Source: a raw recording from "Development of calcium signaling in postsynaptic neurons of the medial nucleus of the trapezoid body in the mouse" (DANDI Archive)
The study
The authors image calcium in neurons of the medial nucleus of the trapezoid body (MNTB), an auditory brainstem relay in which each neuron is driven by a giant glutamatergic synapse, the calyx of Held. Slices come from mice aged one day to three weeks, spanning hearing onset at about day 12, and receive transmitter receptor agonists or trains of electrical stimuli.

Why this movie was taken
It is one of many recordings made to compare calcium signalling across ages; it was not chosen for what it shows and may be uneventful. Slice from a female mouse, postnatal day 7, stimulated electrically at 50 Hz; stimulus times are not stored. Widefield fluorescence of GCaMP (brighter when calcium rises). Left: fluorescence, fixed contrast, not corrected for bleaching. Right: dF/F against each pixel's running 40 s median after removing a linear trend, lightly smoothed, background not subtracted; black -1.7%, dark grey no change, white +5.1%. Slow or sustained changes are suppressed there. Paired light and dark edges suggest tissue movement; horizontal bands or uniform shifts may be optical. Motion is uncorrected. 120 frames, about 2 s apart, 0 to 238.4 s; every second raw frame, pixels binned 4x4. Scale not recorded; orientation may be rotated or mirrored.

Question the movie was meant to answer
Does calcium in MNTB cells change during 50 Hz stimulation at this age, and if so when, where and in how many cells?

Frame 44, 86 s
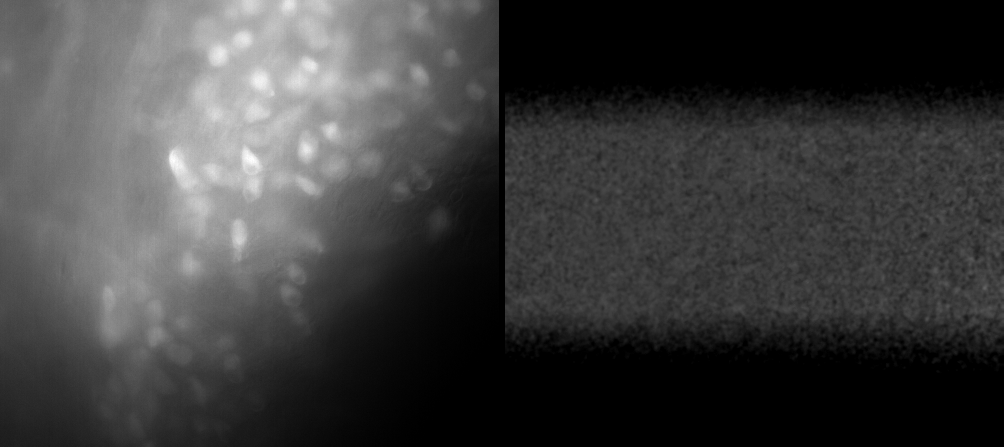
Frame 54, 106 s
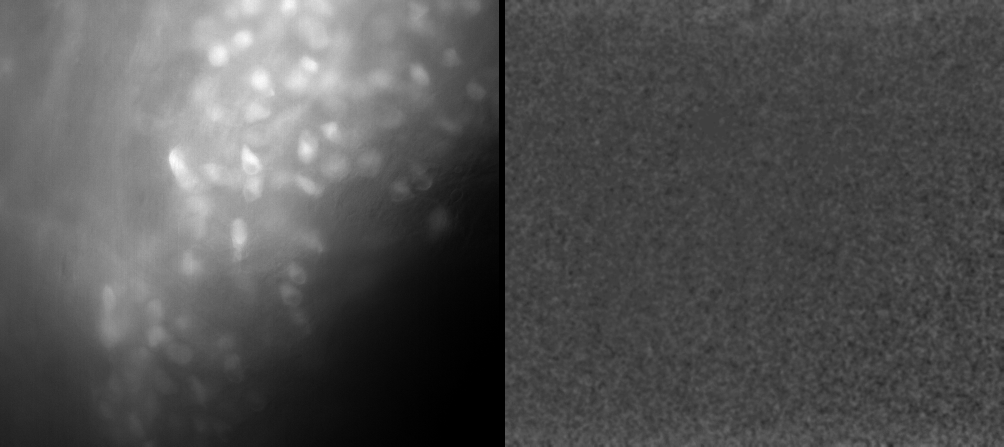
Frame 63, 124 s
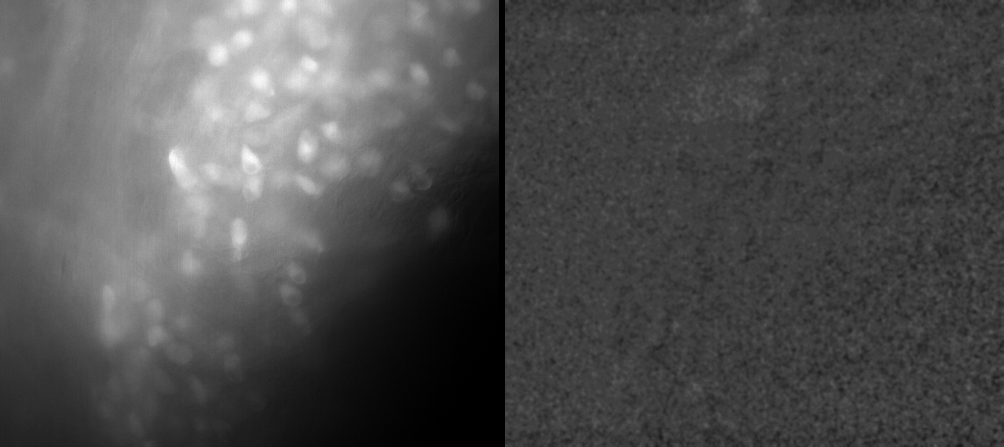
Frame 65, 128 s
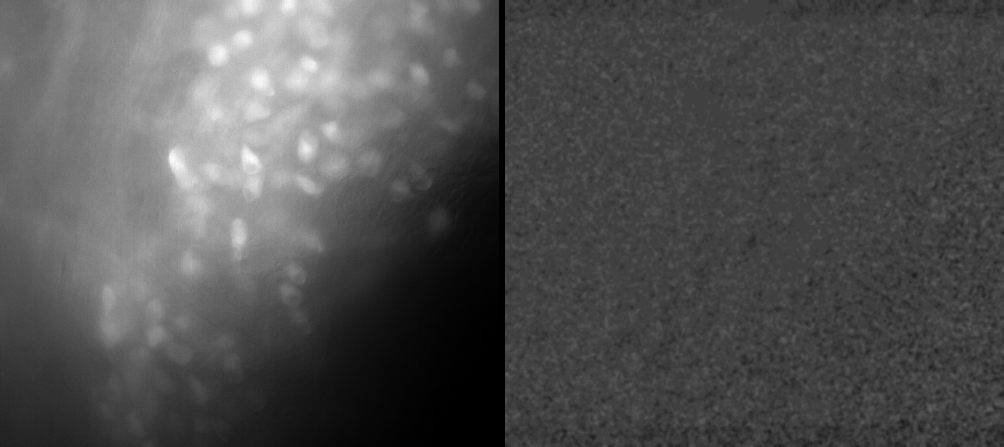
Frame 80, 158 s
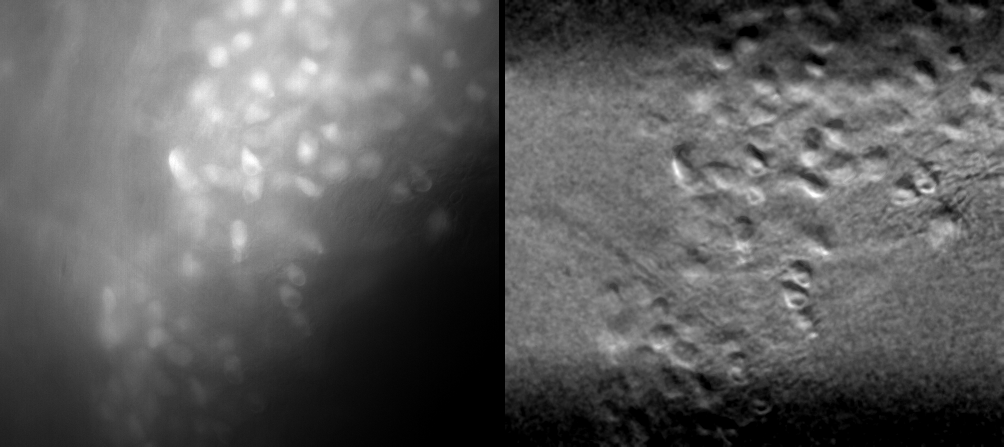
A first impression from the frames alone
Abrupt local rise in one small cluster, the best candidate for a driven or spontaneous event. Seen: a soft filled spot appears between two visible somata at 120-122 s, reaches about 0.9% above its surroundings, and the lightened patch looks broader toward the fibre side at 124 s. The spot has about halved by 128 s and leaves a residue. It has no dark partner and the slice is almost still. Central neurons, which are visible throughout, do not jump. Known: each MNTB neuron is driven mainly by one calyx, so recruiting a few axons would produce a sparse response. Inference: this is either a small driven group or spontaneous or glial activity. Its timing matches the jump seen in companion day-7 recordings only if the protocol was the same. The broadening could be spread between neighbours, but slower rises in adjacent sources may account for it.

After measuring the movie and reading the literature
Two adjacent spots, perhaps answering the stimulus
In one newborn-mouse auditory brainstem slice where no visible cell responded, two neighbouring cell-sized spots brightened once, by about 1 to 1.5%, when sister recordings show signs of the stimulus, so this may be a weak response of one or two out-of-focus neurons.

What is not tested comes first. The file has no stimulus log, and repeat trains, blockers and the full-rate raw frames were not available. The event is one event in one movie. That it was evoked, and by which cell type, is inference.

What is seen: between frames 60 and 61 a patch in the upper MNTB brightens in two soma-sized lobes about 34 pixels apart. The eastern reaches 1.5% and the western 1.0%, against a pre-event scatter of 0.1% or less, with an incomplete decay. There is no dark partner, shift is at most 0.22 pixel and focus is stable. It is the strongest slope-corrected local event in the movie, by a detector that found 30 of 30 injected blobs. Of 33 visible somata, 1 exceeds its null, as chance predicts, and the mid-row field is flat.

Could the processing have made it? It is present in both panels, so the running-median dF/F did not create it, though that baseline makes the decay look faster. Binning and 8-bit display limit amplitude accuracy. Keeping every second frame hides onset order within 2 s and could miss brief events elsewhere. Horizontal bands were divided out using same-row tissue.

The case for a response is timing. In raw frame numbers four of five companions first rise at 123 and one at about 127; the spot first rises at 122. In three day-7 companions bubble-like objects appear by raw 125-129 at the field edge, which I read as electrolysis at the electrode and so as a mark of the train. This fits the 5 s train in Methods.

The case against: 7 of 11 filled detections in this movie fall outside that window, at two or more other sites, and companions show confined events outside it too. A neighbour began to ramp 30 s before. Companion jumps are not cell-specific in three of five, and one is later by about 4 s. I therefore put an evoked response at 0.65 and a spontaneous event at 0.25. GlyT2-Cre expression favours a neuron over glia.

The broadening is not spread: both lobes are up in frame 61, and later growth is a separate western ramp.

The nearest opened paper, PMC13679670, already says that midline stimulation drives some cells to spike and leaves others with EPSPs only. What is left is a single faint instance of sparse activity, ordinary if evoked.

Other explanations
1) Spontaneous or slow local activity, coincident by chance: about 0.25. For: 7 of 11 filled detections in this movie fall outside raw 119-133, as do 8 of 12 in 206 and 28 of 30 in 192, though some of these are bubbles or ramps; source B ramped about 30 s before. Against: the strongest of them falls at the expected time. Chance is about 3% for the top event alone, nearer 10% if each of three sites is counted (inference).
2) Glia or neuropil: about 0.04. Against: GlyT2-Cre expression, though Cre activity is described as variable; lobes are compact.
3) Motion, focus, banding or an optical stimulus effect: about 0.05. Against: no dark partner, at most 0.22 px shift, survives same-row and annulus correction, local. The slow ramps B, C and D could be depth drift.
4) Spread between cells: about 0.01. Both lobes rise in the same sampled frame; order within 2 s is unresolved.

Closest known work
PMC13679670 (opened): nearest known. Same: train-evoked calcium rise at P7 and uneven recruitment by midline stimulation. Differs: averages of in-focus cells. Left as new: only one instance of a one- or two-spot event in an otherwise unresponsive field, cause untested.
PMC13197447 (opened, keyword passages): calyceal and non-calyceal inputs to MNTB neurons in gerbil and shrew, electrophysiology; differs in species and method.
PMC7689866 (not opened, abstract start only): one-to-one calyx connection and transient multi-calyceal contact; background.

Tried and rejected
Soma-minus-annulus step test in companions: not a working positive control, mean steps -0.71, -0.23, -0.15, -0.06 and +0.23%; it removes responses shared with surrounding tissue, so the 33-soma null here excludes cell-specific jumps only; the flat mid-row field covers shared ones. Field means detect companion changes, but the unregistered jump grows with brightness clearly in 206 (6.3 to 21.4% by quartile) and partly in 192 (2.3 to 5.7), not in 234 (4.9, 7.3, 6.9, 5.1), 207 or 245, so they serve as time marks, not proven cell calcium. In 234, 207 and 245 the left reference columns rose about as much as or more than the MNTB window. Simple disk-minus-ring ranking: top hits were motion and a ramp, the spot ranked eighth. Change-map SD: dominated by banding. Spread: rejected. Post-train ramps as a general effect: mixed, drift not excluded.

